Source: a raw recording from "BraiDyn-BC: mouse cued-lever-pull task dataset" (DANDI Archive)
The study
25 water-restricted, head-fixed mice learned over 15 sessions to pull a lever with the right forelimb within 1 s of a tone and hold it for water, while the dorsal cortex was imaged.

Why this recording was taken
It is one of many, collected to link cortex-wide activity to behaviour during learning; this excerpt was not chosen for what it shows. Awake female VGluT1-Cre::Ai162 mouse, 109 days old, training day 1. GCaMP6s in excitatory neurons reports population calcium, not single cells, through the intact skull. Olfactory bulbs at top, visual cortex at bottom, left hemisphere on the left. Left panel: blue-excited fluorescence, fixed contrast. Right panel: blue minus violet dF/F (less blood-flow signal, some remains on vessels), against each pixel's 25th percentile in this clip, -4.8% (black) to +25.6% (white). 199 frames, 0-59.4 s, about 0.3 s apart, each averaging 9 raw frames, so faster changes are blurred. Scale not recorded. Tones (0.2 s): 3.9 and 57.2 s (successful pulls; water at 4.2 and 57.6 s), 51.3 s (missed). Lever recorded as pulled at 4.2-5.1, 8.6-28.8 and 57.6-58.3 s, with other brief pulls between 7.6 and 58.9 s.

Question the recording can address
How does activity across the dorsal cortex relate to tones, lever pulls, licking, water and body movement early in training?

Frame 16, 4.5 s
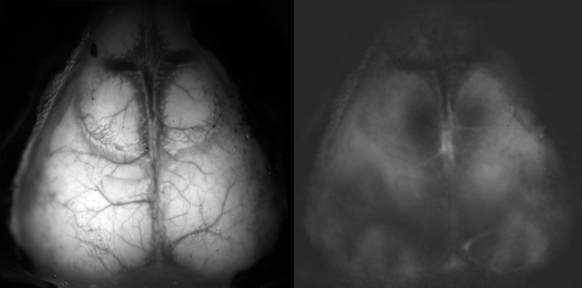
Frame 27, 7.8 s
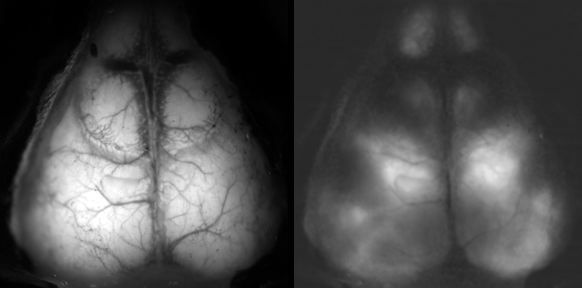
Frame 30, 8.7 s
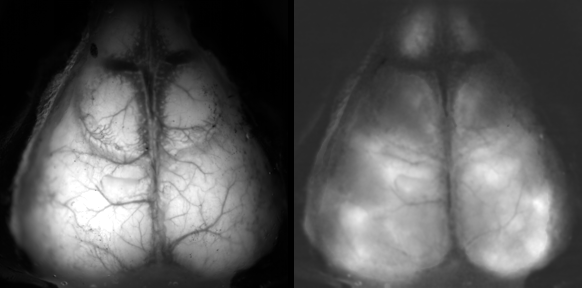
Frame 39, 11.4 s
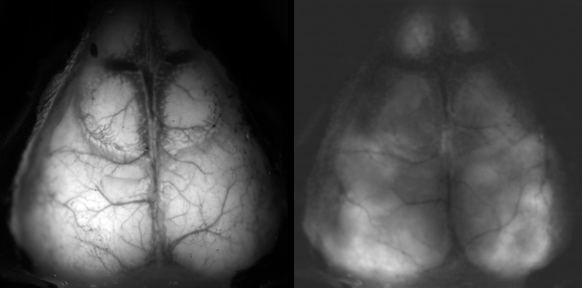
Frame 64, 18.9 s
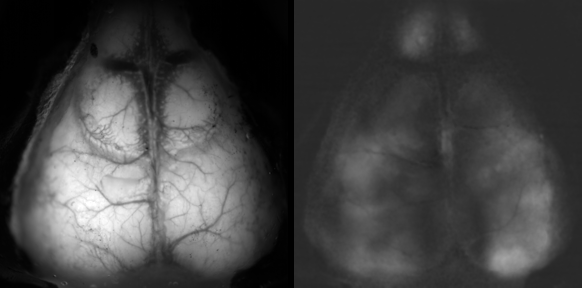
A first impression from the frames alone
Medial and lateral frontal cortex belong to opposite movement modes. In the two rewarded trials, with licking, lateral frontal cortex is active and a paired medial frontal oval stays dim. In untoned limb/trunk bouts the map inverts: a paired medial frontal patch joins the somatosensory areas while lateral frontal cortex stays low or falls below reference (clearest at 28.8 and 30.3 s). The earlier notes treat these as separate dips and exclusions. Together they suggest two frontal modes, an orofacial/lateral one and a limb-posture/medial one, which may suppress each other or simply receive different input (inference). Since regions of one hemisphere change in opposite directions, uniform brain motion or one global blood signal cannot explain it.

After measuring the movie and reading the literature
Frontal areas lean differently, but rise and fall together
In this mouse the outer front of the cortex was brighter when it licked for water and the inner front was brighter in some body-movement bouts, but over the whole minute, and in five other recordings, the two areas mostly rose and fell together instead of opposing each other.

The frontal cortex does show two contrasting maps at the chosen moments. In the first rewarded trial lateral frontal cortex rises 5-7% and a medial oval 1.5-3%. At 28.8 s, with limb somatosensory cortex active, the medial area is 5-6% and the lateral area near zero. The dim oval and the bright patch overlap on both sides.

The claim built on them, that the areas belong to opposite modes, fails its own test in 6 of 6 movies. With global and violet signals removed, medial and lateral frontal cortex correlate positively in 12 of 12 hemispheres from four mice (0.34-0.87), and still do with licking and body movement removed (0.38-0.86). Only 7 of 216 six-second windows show r below -0.3. The method can see opposition: lateral frontal versus limb S1 reaches -0.71 in one mouse.

The details also soften. The medial oval is clearly dim in one of two rewarded trials. The lateral fall below reference is about 1%, mostly left, and flat in blue light alone. Lateral cortex is high at 49-56 s without lick contact or pull, and equals medial at a lick-and-pull moment at 39.9 s.

What survives is a difference in weighting. The lick sensor weighs more on lateral than medial cortex in 12 of 12 hemispheres, but significantly in 6. Body movement favours medial in 8 of 12 and lateral in 4. Against even this, medial exceeded lateral in 26 of 61 lick-associated onsets and in just 17 of 32 others. Full lick/limb inversion repeats in 2 of 5 other movies and is absent in another session of this mouse. Medial cortex has a positive limb weight in only 4 of 12 hemispheres, so 'limb/medial mode' is not general.

Processing matters. Averaging nine frames and slow GCaMP6s favour positive correlation and could hide suppression faster than 0.3 s. Scatter through skull links neighbours; the correlation is ordinary for its distance, so independent modes are not excluded. 'Below reference' depends on the 25th percentile of this one-minute excerpt. Blood signal is too small to make the map but contributes to the dip. None of these creates the bilateral contrast in blue light.

Area names, 'limb/trunk' bouts and any cause are untested inference: there was no video. The nearest opened paper records licking and forelimb-pull neurons overlapping in premotor cortex without a clear map; another shows orofacial cortex diverging from neighbouring motor areas. The data paper describes pull-aligned maps but not this contrast. I score it low.

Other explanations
1. Two frontal modes that suppress each other, ~4%. For: the selected frames; 5 of 61 lick and 5 of 32 non-lick events with medial up and lateral down; 7 of 216 six-second windows with r below -0.3. Against: global+violet-removed r positive in 12 of 12 hemispheres (0.34 to 0.87), still positive with lick and movement removed (0.38 to 0.86); r across events 0.75 and 0.78. Fast suppression below 0.3 s is untested.
2. Two independent modes, ~10%. For: medial-lateral correlation is only ordinary for its distance (39th-83rd percentile of matched pairs), so scatter or proximity could supply much of it; one movie's smallest jittered-ROI r was -0.11 (other6 L; main minimum 0.19/0.07). Against: r remains positive at nearly all ROI positions.
3. Blood residue creates the pattern, ~5%. Against: the medial-lateral difference has SD 2.06/2.08 corrected, 1.98/1.84 blue, 0.78/0.72 violet, L/R. For: corrected and violet differences correlate at -0.29/-0.49, subtraction supplies much of the sub-reference dip, and lateral is most anticorrelated with limb S1 0.6 s later (L) or at 1.5 s, the longest lag tested (R), as slow blood or indicator signals could be.
4. Motion, display or reference choice for the map contrast, ~3%; bilateral and blue-only agreement argue against.
5. Unresolved, ~3%.

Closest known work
Nearest opened: PMC10255067 (passages): in head-fixed mice, ALM evokes mouth/tongue movement and the rostral forelimb area lies more medial; neurons are enhanced or suppressed by licking and forelimb pulling, many by both, with no clear tuning map. Same behaviours and overlap; differs in single units, small area, no wide-field map. PMC8285666 (opened, passages): wide-field imaging and electrophysiology, orofacial sensorimotor cortex falls while adjacent secondary motor areas rise; frontal fields diverge, but in whisker-cued delayed licking, not limb bouts. PMC10073205 (opened, passages): segregated motor modules for optogenetically evoked grasp and locomotion-like movement; forelimb only. PMC9671502 (opened, passages): wide-field self-initiated lever pulls, limb S1 most informative; no medial/lateral contrast in passages read. PMC8514445 (opened, passages): activity motifs, general only. PMC12307678 (opened, source). PMC6768091 and PMC6608481 could not be opened: leads only. Left as new: only a small wide-field description of lick versus body-movement weighting in these sessions.

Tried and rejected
Antagonism tested as raw r, global-removed, lick frames excluded, limb+mouth S1 removed (0.18 to 0.75), global+violet removed, plus lick and movement, frame-difference r (0.21 to 0.80), ROI jitter and 6 s windows, frame steps and onset events: none supports it. The onset detector is noisy (some events have near-zero or negative limb change), so its event counts are weak both ways. Body movement was known only in 2 s bins. Violet was rebuilt from the 8-bit left panel (gamma inverted, offset assumed), so it is approximate. ROIs in other mice were placed by eye. other5 records 1 lick despite 3 water drops, so its lick sensor looks unreliable. Global removal can itself create negative correlations, which makes the positive results conservative but the negative limb-S1 seed maps less certain. Two searches were refused for quota.

